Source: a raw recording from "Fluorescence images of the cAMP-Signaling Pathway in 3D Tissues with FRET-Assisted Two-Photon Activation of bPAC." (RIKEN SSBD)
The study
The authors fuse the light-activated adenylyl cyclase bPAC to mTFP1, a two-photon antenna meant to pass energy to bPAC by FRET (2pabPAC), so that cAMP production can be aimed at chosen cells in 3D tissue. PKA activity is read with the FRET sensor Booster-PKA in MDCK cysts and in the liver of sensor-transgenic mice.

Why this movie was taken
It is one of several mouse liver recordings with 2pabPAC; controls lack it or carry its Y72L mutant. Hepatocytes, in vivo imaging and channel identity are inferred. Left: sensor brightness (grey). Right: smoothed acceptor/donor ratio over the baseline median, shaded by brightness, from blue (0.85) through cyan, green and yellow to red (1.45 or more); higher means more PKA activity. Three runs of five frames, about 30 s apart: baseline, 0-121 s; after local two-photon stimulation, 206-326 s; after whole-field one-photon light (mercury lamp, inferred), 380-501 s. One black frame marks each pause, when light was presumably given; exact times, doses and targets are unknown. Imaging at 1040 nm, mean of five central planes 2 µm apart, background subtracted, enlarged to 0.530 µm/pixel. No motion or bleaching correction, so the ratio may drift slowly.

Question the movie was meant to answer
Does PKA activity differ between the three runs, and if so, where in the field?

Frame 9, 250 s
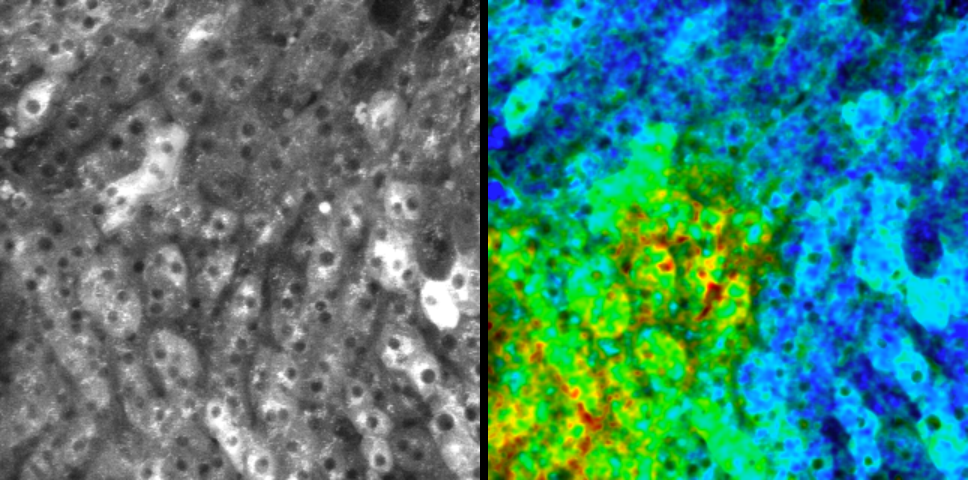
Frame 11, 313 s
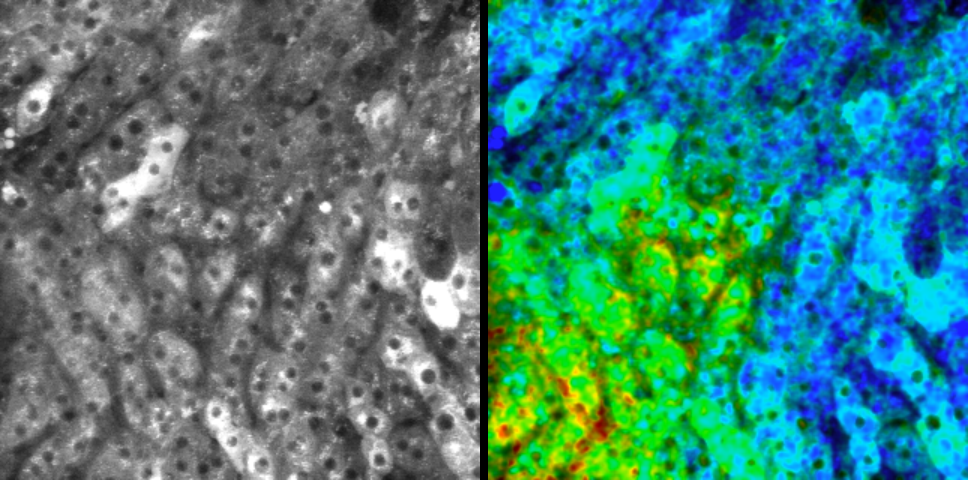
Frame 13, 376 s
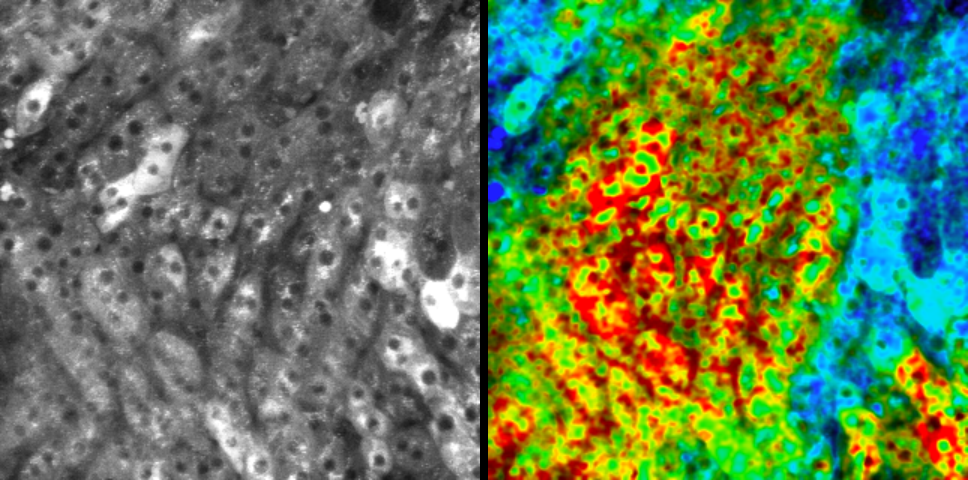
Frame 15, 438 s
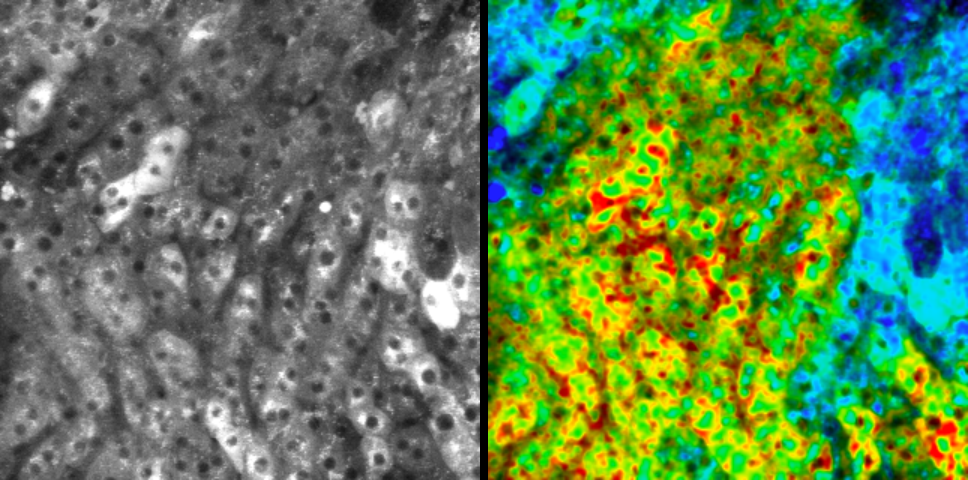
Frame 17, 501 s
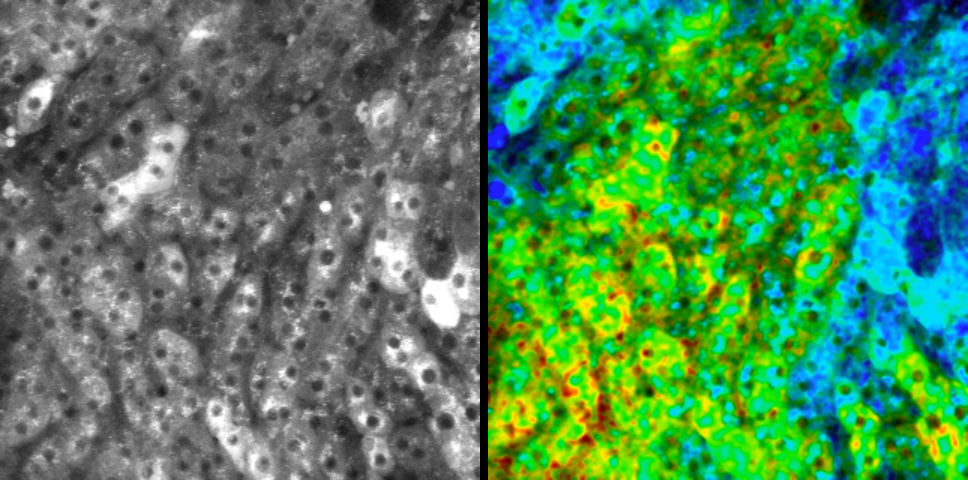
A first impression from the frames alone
Border hepatocytes keep gaining PKA activity after the interior has stopped rising. Seen: between frames 13 and 14 the interior is nearly unchanged while border cells climb and the area widens slightly (about 15 µm by the earlier notes). Both then fall. Established: hepatocytes are gap-junction coupled, and bPAC shuts off within tens of seconds in the dark. Inference: cAMP, or a downstream signal, may leak from strongly activated cells into weakly activated or non-expressing ones. No such spread followed local light, when the cAMP load was probably smaller, so spread may need a large source that exceeds phosphodiesterase capacity. The rival reading is that weakly lit or weakly expressing cells are simply slower.

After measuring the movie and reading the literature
Weakly activated border liver cells peak later
In one of five light-activated mouse liver movies, cells with a weak first response at the edge of the responding area kept raising their PKA signal for about 30 seconds after the strong cells had levelled off; whether they are simply slower or receive a signal from their neighbours cannot be told.

After whole-field light, most of the field responds strongly, with a sharp border against low cells on the right and a separate responding group at lower right. The first reader saw border cells still climbing when the interior had stopped. That is real in this movie. Between frames 13 and 14 the interior changes by 0.005 while 33 of 45 rim tiles rise beyond 3 baseline SD and none falls. The right rim gains 0.068. The edge moves about 5.5 µm, then stops; cells behind barely change. Image shift is at most 0.15 px, and the right rim's grey texture is as stable as in baseline, so movement or focus does not explain it there. The plates gain more, 0.132, but their texture changes, so focus may contribute. Plane averaging and smoothing blur the edge but cannot make it rise.

It does not repeat. In four other whole-field movies with active bPAC, 4 of 92, 2 of 51, 1 of 80 and 0 of 13 rim tiles rise, including the one with a similar sharp border. In all four the interior is already falling, so a brief rise may have been missed; that is an excuse, not support.

The cause is untested. Gap-junction passage of cAMP is known elsewhere, and hepatocytes carry connexin32 and connexin26, so leakage into the first row could look like this. But weakly activated cells could also peak later on their own, while strong cells sit near the sensor ceiling (inference). A model with uncoupled cells and one with leak into inactive neighbours fit equally (chi2 206 and 208), neither to within noise.

Distance should discriminate. A first comparison favoured leakage, but its distant group included a region with high baseline. Among low-baseline patches, gain depends steeply on first response and not consistently on distance: it increases with distance in one response range and falls slightly in the weakest. Few weak patches lie beyond 30 µm and some lie between two sources. Against slow weak cells, weak patches in the other movies do not rise either.

The reader's contrast with local light does not hold as evidence: no rim rose then, but that response was already past its peak when imaging resumed.

I lean slightly towards slow weak cells, without excluding leakage. The source paper could not be found, so whether it reports this is unknown. Imaging within seconds of the light, an mTFP1 image to mark expressing cells, and a gap-junction blocker would decide it.

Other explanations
1. cAMP passing through gap junctions from strong to weak or non-expressing hepatocytes: about 35%. Seen for it: one-row band along the border in one movie; largest gain in plates between two strong areas (focus caveat); the 0.03-0.08 group above. Against: it stops after about one row with no advance after frame 14; no consistent dependence on distance; absent in 4 of 4 other movies, including other3 with its similar border. A leak model fits no better (chi2 208 against 206 for uncoupled cells), so these time courses cannot separate the two. 
2. A secreted signal crossing the extracellular space: about 3%. A fast diffuser should reach the cells behind, which stay nearly flat. 
3. Artefact (movement, focus, clipping, bleaching, averaging): about 7%, mainly for the plates. Registration, grey texture and medians argue against it for the right rim. 
Local light: after it no rim rises and the edge falls in step with the spot (main, 0-5 µm step -0.018). But the spot is already falling by about 20% per frame and the gap between runs was longer (about 81 s against 54 s by the listed times), so this does not show that spread needs a large source.

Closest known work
Nearest opened: PMC12704752 (passages read): cAMP diffuses through gap junctions from granulosa cells to the oocyte in about 10 min, largely blocked by carbenoxolone. Same proposed mechanism with live cAMP imaging; differs in tissue, hormone stimulus, slower time scale and use of a blocker. What would be left as new is only the setting: intact liver, light-made cAMP, PKA readout, about one cell row in 30 s, and here the mechanism is not shown. 
PMC3849486 (passages read): Cx26 lets cAMP spread between HeLa cells and evens out PKA activation; Cx32 and Cx43 did not in that setting. Cultured cells. 
PMC7866863 (passages read): cAMP from Cx43 donor cells is detected in coupled reporter cells. Engineered HeLa. 
PMC11496778 (passages read): Booster-PKA shows radial PKA activation around PGE2-discharging cells. Same sensor and an outward spread; secreted signal, cultured cells. 
PMC8522238 (passages read): bPAC photocurrent peaks within 1.2 s and decays with a half-time of 10 s in neurons; no neighbour effect in the passages seen. 
PMC13360413 (passages read): graded bPAC-driven cAMP; no neighbour test in the passages seen. 
PMC3887319 (passages read): abstract says hepatocytes have Cx32 and Cx26; its reference list names work on Cx32 enhancing glucagon-stimulated glucose output in mouse liver (title only).

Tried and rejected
Near-versus-far matching first favoured leakage (gain 0.053-0.059 near, 0.017-0.019 far at responses 0.03-0.13). The far group included the high-baseline lower-left region, near the top of the range; without it the consistent dependence disappeared, but almost no weak low-baseline patches remain beyond 30 µm, so the test has limited power. In other2 the same matching gave the opposite (0.08-0.13: -0.005 near, +0.016 far). Filling dark pixels with 1.0 gave a false outside rise in other3; masking removed it. A first model used unphysical parameters and was replaced by a bounded fit, several of whose parameters still sit on their bounds. A focus change was tested by grey texture: rejected for the right rim, not for the plates.

